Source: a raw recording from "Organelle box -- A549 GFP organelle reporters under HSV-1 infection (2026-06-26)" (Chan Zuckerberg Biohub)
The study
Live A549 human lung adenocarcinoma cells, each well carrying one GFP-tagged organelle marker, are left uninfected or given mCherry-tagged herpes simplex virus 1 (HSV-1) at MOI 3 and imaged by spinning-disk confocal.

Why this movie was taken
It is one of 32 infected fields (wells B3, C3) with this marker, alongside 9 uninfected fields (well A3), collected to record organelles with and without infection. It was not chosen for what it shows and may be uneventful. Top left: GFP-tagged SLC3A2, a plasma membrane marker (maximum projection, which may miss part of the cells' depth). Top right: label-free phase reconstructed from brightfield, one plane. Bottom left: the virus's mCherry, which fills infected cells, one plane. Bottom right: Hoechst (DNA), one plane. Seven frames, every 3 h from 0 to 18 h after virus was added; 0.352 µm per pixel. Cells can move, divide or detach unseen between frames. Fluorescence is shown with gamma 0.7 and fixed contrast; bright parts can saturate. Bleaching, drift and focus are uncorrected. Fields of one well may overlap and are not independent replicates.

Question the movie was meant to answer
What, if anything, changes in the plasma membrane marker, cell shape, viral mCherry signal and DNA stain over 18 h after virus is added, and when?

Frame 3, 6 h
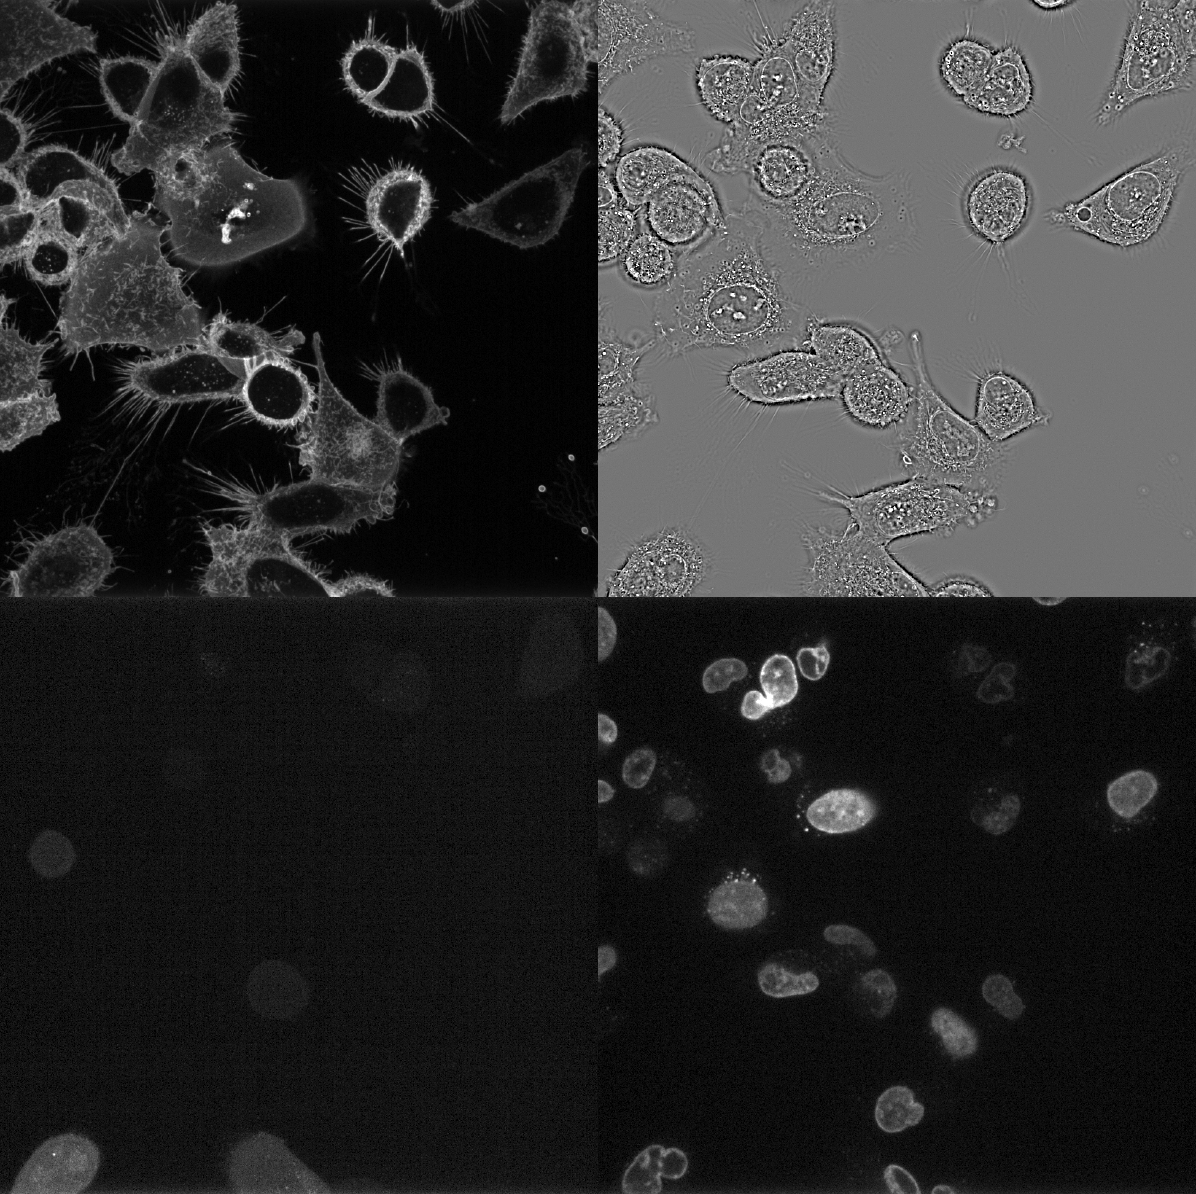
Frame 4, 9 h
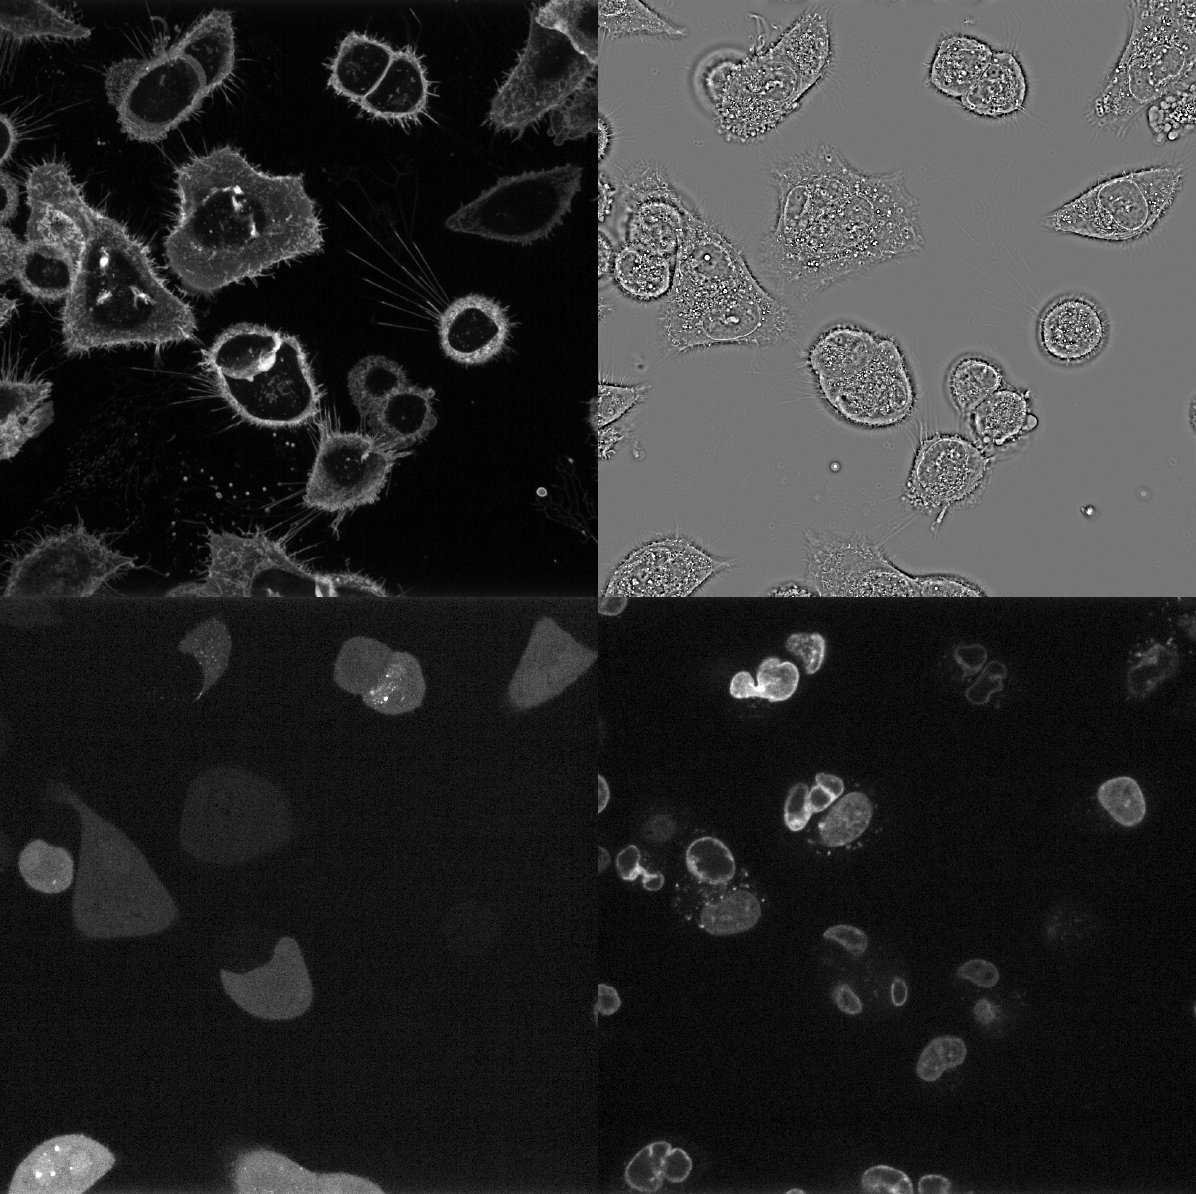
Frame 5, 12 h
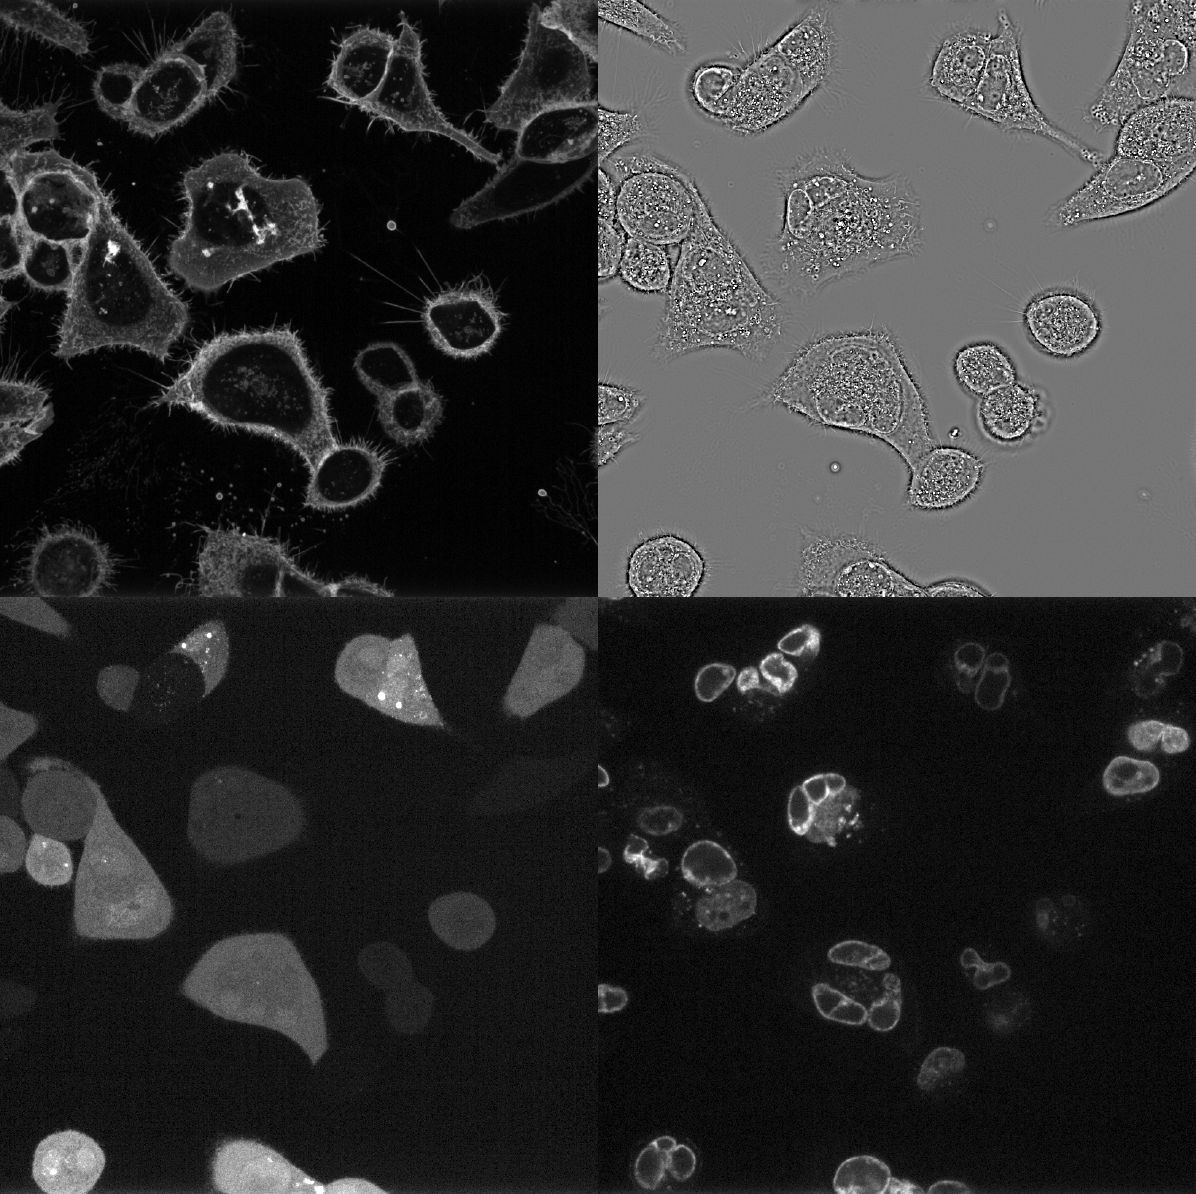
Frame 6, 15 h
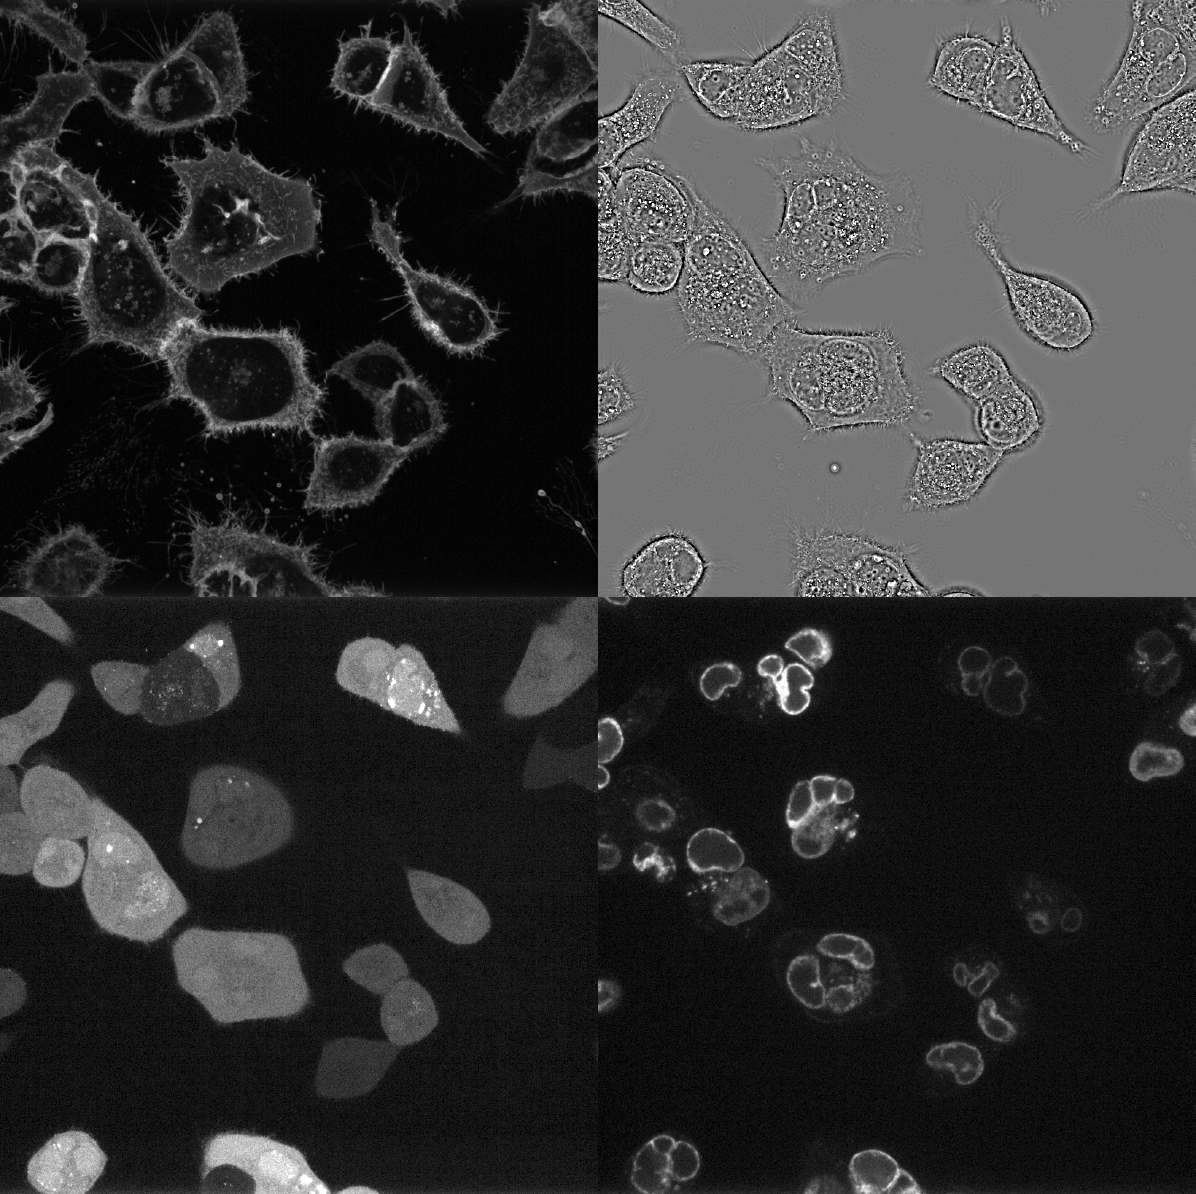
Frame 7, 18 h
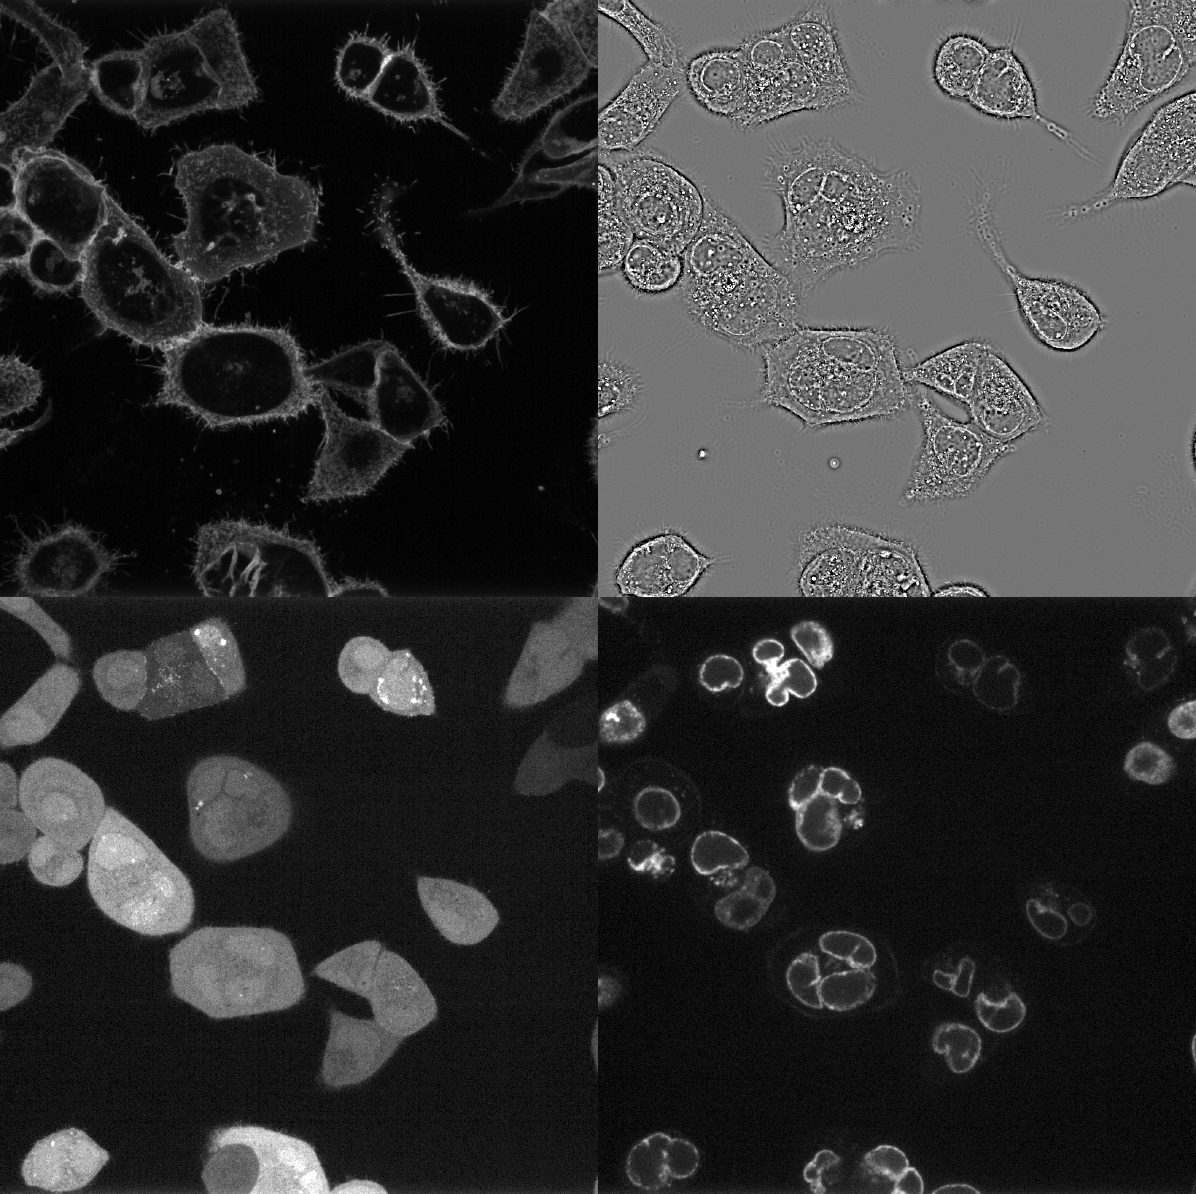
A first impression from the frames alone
Nuclei within one outline progress through chromatin margination at different rates. Seen: rimmed nuclei lie next to larger textured nuclei in both broad cells at 9 h. The upper cell's large nucleus becomes rimmed by 18 h while the lower cell's lags, and the syncytium's third nucleus gains a clearer rim late. Established: replication compartments can displace host chromatin to the periphery. Inference: if cytoplasm is shared, viral proteins are available to all nuclei, yet stage seems set per nucleus by its genome content or time of genome arrival. The late clearing raises a second question: did those nuclei receive genomes before fusion, or are they changed by imported viral proteins alone?

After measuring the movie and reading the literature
Two fused infected cells hold nuclei out of step
In two of the three herpes-infected cells examined, a nucleus with normal DNA texture lay beside nuclei whose DNA was already pushed to the rim, although the same red viral marker ran through the whole cell, which suggests that cell fusion had joined nuclei at different stages of infection.

What these images cannot test comes first: no viral genome or replication protein was labelled, and Hoechst is a single plane, so the cause of any lag is open.

During HSV-1 infection replication compartments push host chromatin into a rim. The reader claimed that nuclei in three outlines did so at different rates. Nuclei are out of step in two of the three. In the lower cell the large nucleus has a rim-to-centre ratio of 1.11 at 9 h and 1.00 at 12 h beside a partner at 5.29 and 4.17, stable to shifted seeds, with similar edge sharpness and radius. It then develops holes and has an intermediate pattern at 18 h. The upper cell's large nucleus reads 1.00 at 9 h and 3.41 at 18 h; its values between are spoiled by overlap. The third outline fails: at 9 h one nucleus was in a separate cell, and at 12 h all three were rimmed.

Shared cytoplasm is supported. mCherry at three sites in each broad cell agrees within 13% at 9 h, while a real boundary in that frame drops to 6%. Evenness falls later to 70-85% as nuclei become brighter than cytoplasm. The membrane marker is less clear: bright SLC3A2 bodies lie between the nuclei at 9 h, and low signal there is shown only at 12 h. GFP is a maximum projection, which can superimpose bodies from other depths.

At 6 h each broad cell had one textured nucleus and background red; at 9 h rimmed nuclei had been added and red was continuous. Fusion of cells at different infection stages fits, but the event fell between frames and the lower donor was not found. Onset is known to differ by more than 3 h between cells, so a later start suffices and different rates are not shown. The lower laggard is responding: holes in its DNA stain match mCherry-rich areas, r = -0.71 by 18 h.

Against a general rule, one fused cell in C_3_8 has nuclei in step, and an unfused mCherry-positive cell in B_3_14 keeps a textured nucleus to 18 h. Among three other infected movies there is one weak repeat. Two uninfected movies show no rimming.

The record has no paper. The nearest paper opened, PMC5671993, reports asynchrony between cells; the limited search found none within an HSV-1 fused cell. This adds two live examples of an expected consequence of fusion, and leaves open whether recipient nuclei had genomes before fusion.

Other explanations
1. Focus or cap slice: unlikely for the lower cell (edge width, radius) and the upper at 9 h; likely for the syncytium's third nucleus. Hoechst is one plane, so not fully excluded. About 5% for the broad cells.
2. Separate or engulfed cells: against, continuous mCherry (0.87-0.89 at 9 h against 0.06 at a real boundary) and low SLC3A2 between nuclei at 12 h; for, strong SLC3A2 bodies between nuclei at 9 h. About 10%.
3. Nucleus-intrinsic slowness (size, ploidy, cell state): for, both laggards are the recipients' own nuclei, and an unfused mCherry-positive cell in B_3_14 stays textured to 18 h (0.81-0.94); against, laggard and partner in the lower cell have similar cross-sections. About 20%.
4. Later start at the same rate against truly different rates: not separable with two cells and 3 h frames. 'Different rates' is not shown.

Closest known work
Nearest: PMC5671993 (opened, passages): HSV-1 mCherry onset differs by more than 3 h between cells at MOI 5. Same: asynchronous infection. Differs: between separate cells, not nuclei in one cytoplasm.
PMC6832731 (opened, passages): gradual chromatin margination as replication compartments enlarge in single cells; passages read do not treat syncytia.
PMC5161387 (opened, passages): expression correlates with number of initiating genomes per cell; nothing found on nuclei in syncytia.
PMC5962101 (opened, passages): HSV-1 syncytia under salubrinal; nuclei counted, not staged in passages read.
PMC13757682 (opened, passages): review of nuclear remodelling.
PMC5378911, PMC8673650 (not opened): margination and capsids.
Left as new: two live examples of nuclei out of step in one mCherry-continuous cell.

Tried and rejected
Watershed masks merged touching nuclei and were replaced by radial profiles. Upper large nucleus at 12 and 15 h and overlapped C_3_15 nuclei give unreliable ratios. 'No membrane at 9 h' was dropped after the line-profile test with real walls as controls. The mCherry-dilution argument was dropped as circular. mCherry level as a stage clock was dropped: about 20% of bright samples have low ratios, some being seeds on chromatin bridges and some real single cells. Donor mCherry conservation was not testable because expression rises. The last search was refused.

